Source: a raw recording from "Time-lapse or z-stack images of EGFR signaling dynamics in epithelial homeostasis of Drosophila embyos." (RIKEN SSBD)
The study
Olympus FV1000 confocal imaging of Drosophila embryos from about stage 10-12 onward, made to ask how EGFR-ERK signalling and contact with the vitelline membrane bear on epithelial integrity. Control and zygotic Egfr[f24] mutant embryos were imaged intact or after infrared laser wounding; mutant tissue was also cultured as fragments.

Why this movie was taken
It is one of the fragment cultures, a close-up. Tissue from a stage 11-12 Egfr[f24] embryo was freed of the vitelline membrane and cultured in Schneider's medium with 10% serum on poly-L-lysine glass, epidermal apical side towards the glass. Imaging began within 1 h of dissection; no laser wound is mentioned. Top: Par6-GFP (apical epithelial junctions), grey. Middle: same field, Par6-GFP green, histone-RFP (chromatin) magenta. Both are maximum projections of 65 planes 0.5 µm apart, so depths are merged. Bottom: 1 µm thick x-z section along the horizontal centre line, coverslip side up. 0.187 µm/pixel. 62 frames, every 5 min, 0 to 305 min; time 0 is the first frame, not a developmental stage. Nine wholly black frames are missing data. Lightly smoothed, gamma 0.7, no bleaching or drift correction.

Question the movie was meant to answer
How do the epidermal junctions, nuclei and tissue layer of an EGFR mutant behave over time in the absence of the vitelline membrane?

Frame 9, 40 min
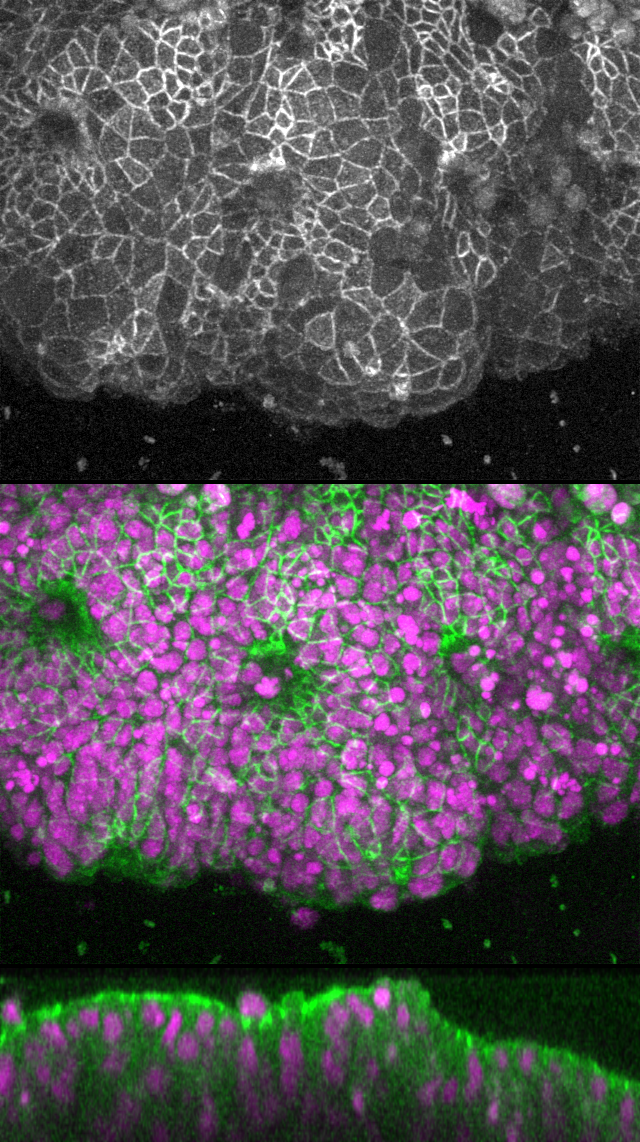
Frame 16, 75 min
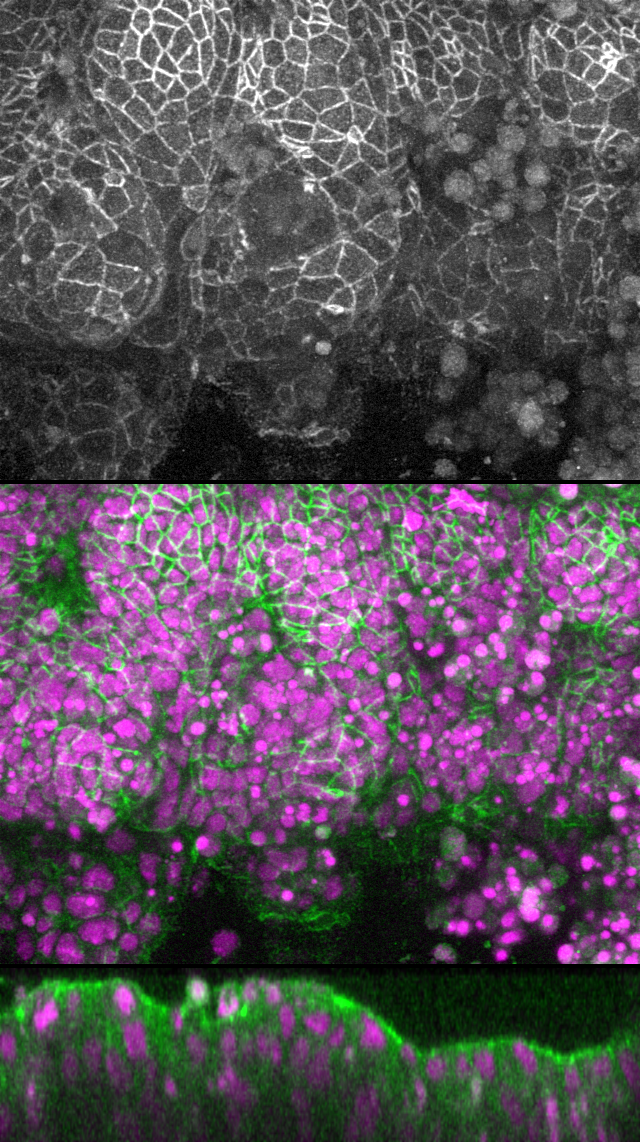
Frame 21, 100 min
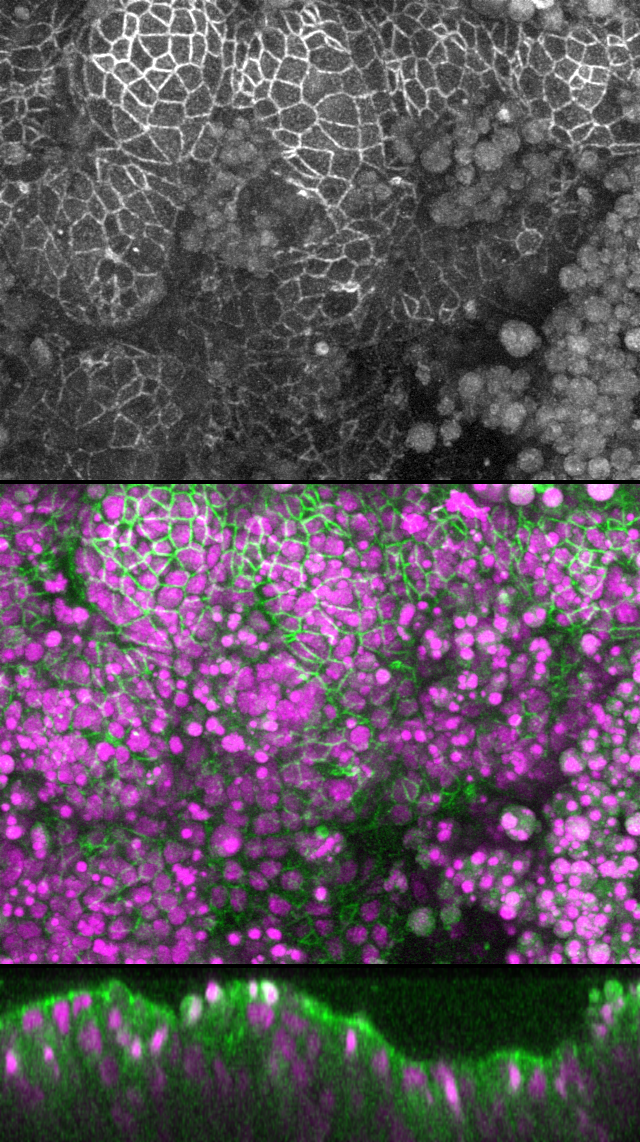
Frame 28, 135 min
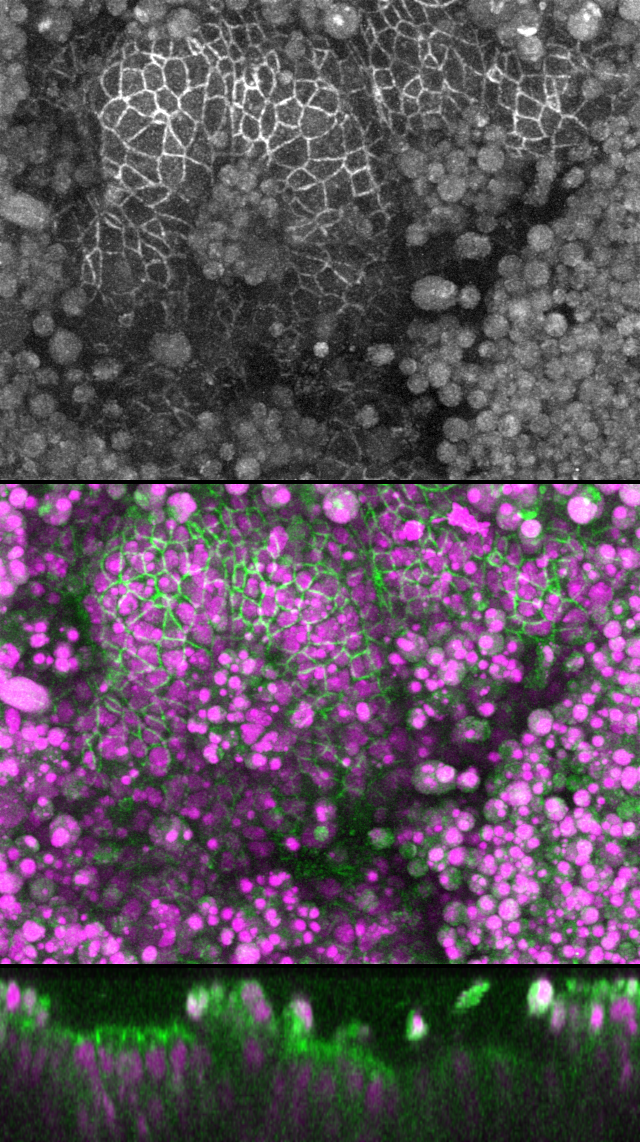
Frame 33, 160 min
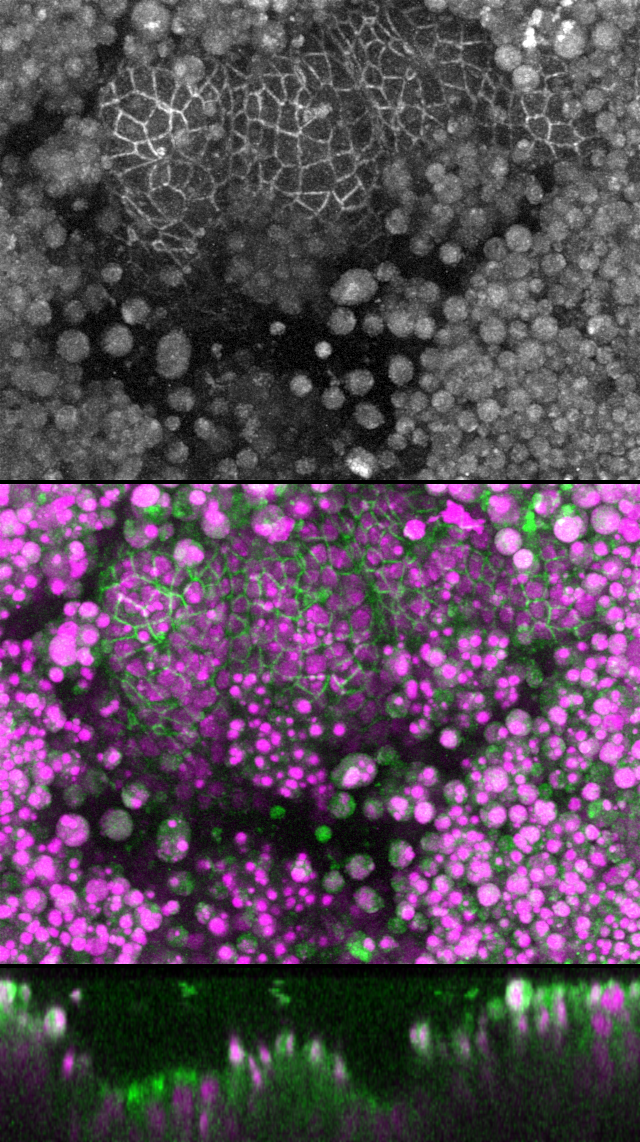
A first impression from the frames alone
Cell loss starts at pit-like sites about one segment apart and appears one site after the other. Frames: rounded cells with diffuse Par6 and compact chromatin collect at the third patch by about 60-75 min and at the middle patch by about 80-100 min, roughly 45 µm apart. The sheet between them keeps closed outlines. The first patch shows no comparable cluster while it can be followed. Knowledge: loss of EGFR raises hid across most of the epidermis, so such local sites are not simply predicted. Inference: pit cells may be more vulnerable, bending may strain them, or corpses may exit there. The delay may reflect segment age or a disturbance spreading from the torn end. Only two sites were seen.

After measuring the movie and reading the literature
Rounded cells gather between pits, then at one
In one cultured piece of fly embryo skin lacking the EGF receptor, rounded cells gathered first midway between two pit-like spots and about half an hour later at a neighbouring pit, so there is an order, but starting at pits fits only one of the two clear clusters.

Three results go against the first reader's title. Of two clear clusters, one is at a pit-like lip. Rounded cells are no nearer to the four lips than chance in 7 of 7 frames tested. The other explant, Fig5F, starts at an edge lobe and shows no pit series, so 0 of 1 further movies repeats it.

What is seen is an order. Rounded cells with diffuse Par6 and compact chromatin rise on the right from 3 at 40 min to 11 at 70 min. In the middle they stay at 0-2 to 70 min and reach 6 at 80 min. The zone between holds 0-2, and its junction outlines remain closed. Compact chromatin alone gives a noisier picture, with a clear rise on the right but only a late one in the middle.

The first cluster lies about midway between lips 3 and 4, 19-21 and 15-16 um away. Shifting the hand-placed lips by 3 um leaves this unchanged in at least 96% of draws. That place was a junction-poor strip by 15-45 min, perhaps a furrow, perhaps a dissection injury, perhaps partly depth. The second cluster is at pit 2 from about 75-80 min. The first patch is free to 85 min, then a few rounded cells gather beside it, when loose cells lie near.

The cause is untested. My draft favoured indentation with loss of apical support. The one depth test available, along y about 240, gave no consistent excess of rounded cells on lower ground, and several frames lean the other way. It misses the clusters by some 10 um, so indentation is neither supported nor excluded. A disturbance spreading from the right edge fits the order; trapping of loose cells in gaps may sharpen the clusters. Caspase activity, tracheal fate and segment boundaries were not marked, and there was no control explant.

The maximum projection merges depths and could put deep compact nuclei beneath a pit. The Par6 disc requirement and x-z views with cells on the glass side make that unlikely for the clusters themselves.

The source paper, PMC10108703, already reports that grooves, pits and wounds sensitise EGFR-mutant epithelia to apical extrusion, that collapse spreads, and that explants fold and extrude cells apically before collapsing. What is left is the position and order of two sites in one explant: a small, unreplicated detail of a known process.

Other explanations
(1) Passive trapping: loose cells collect in gaps between bulges that touch the glass. For: later cells lie free in gaps. Against: the first bright rounded bodies at 35-45 min appear inside the strip, but 5-10 min sampling and two missing frames do not allow tracking of single cells. About 0.25.
(2) Disturbance spreading from the right or lower edge: right, middle, left order, a loose-cell pool at lower right from 60 min, and an edge-lobe start in Fig5F. Untested: no wound or edge was manipulated. Three positions in one explant cannot separate it from segment age. About 0.45 for the delay.
(3) Dissection damage at the first strip, junction-poor by 15 min: about 0.25; low signal could also be depth.
(4) Patterned hid or EGFR ligand source: no reporter here; about 0.1.
(5) Projection, drift or focus artefact: maximum projection merges depths and could place deep compact nuclei under a pit; round-cell scoring needs a Par6 disc as well, and positions were measured against lips, not fixed pixels. About 0.05 for the clusters; higher for the compact-chromatin counts.

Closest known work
Nearest, opened: PMC10108703 (the source). Same: apical extrusion at grooves and pits in EGFR mutants, spreading collapse, rapid collapse without vitelline membrane (13 fragments). Differs: sites shown for head and salivary gland in intact embryos, not for positions within explants. Left as new: only the positions and order in one explant, the first lying between pit-like lips.
PMC6231689 (opened, passages): EGFR signal undulates, peaks near segment boundaries, keeps hid off. Differs: intact embryos, no extrusion dynamics.
Not opened, abstracts only: PMC11472926 (reduced EGFR signalling and clustered apoptosis in pupal epidermis), PMC3226689 (EGFR/ERK in embryonic repair), both; PMC5126554 (fold and JNK-dependent apoptosis in wing disc).

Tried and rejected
My earlier draft made indentation the main cause at 0.55; the depth test did not support it and it was lowered. Par6 blobs alone hit ordinary cells and were replaced. Compact chromatin alone is not used for onset (134 hits at 0 min; noisy order). Pit-proximity rotation test: no enrichment, underpowered. Disc counts were repeated with other offsets, radii and jitter. Tests that need missing material: caspase, trachealess or Engrailed markers, depth at the clusters, control explants, more explants.

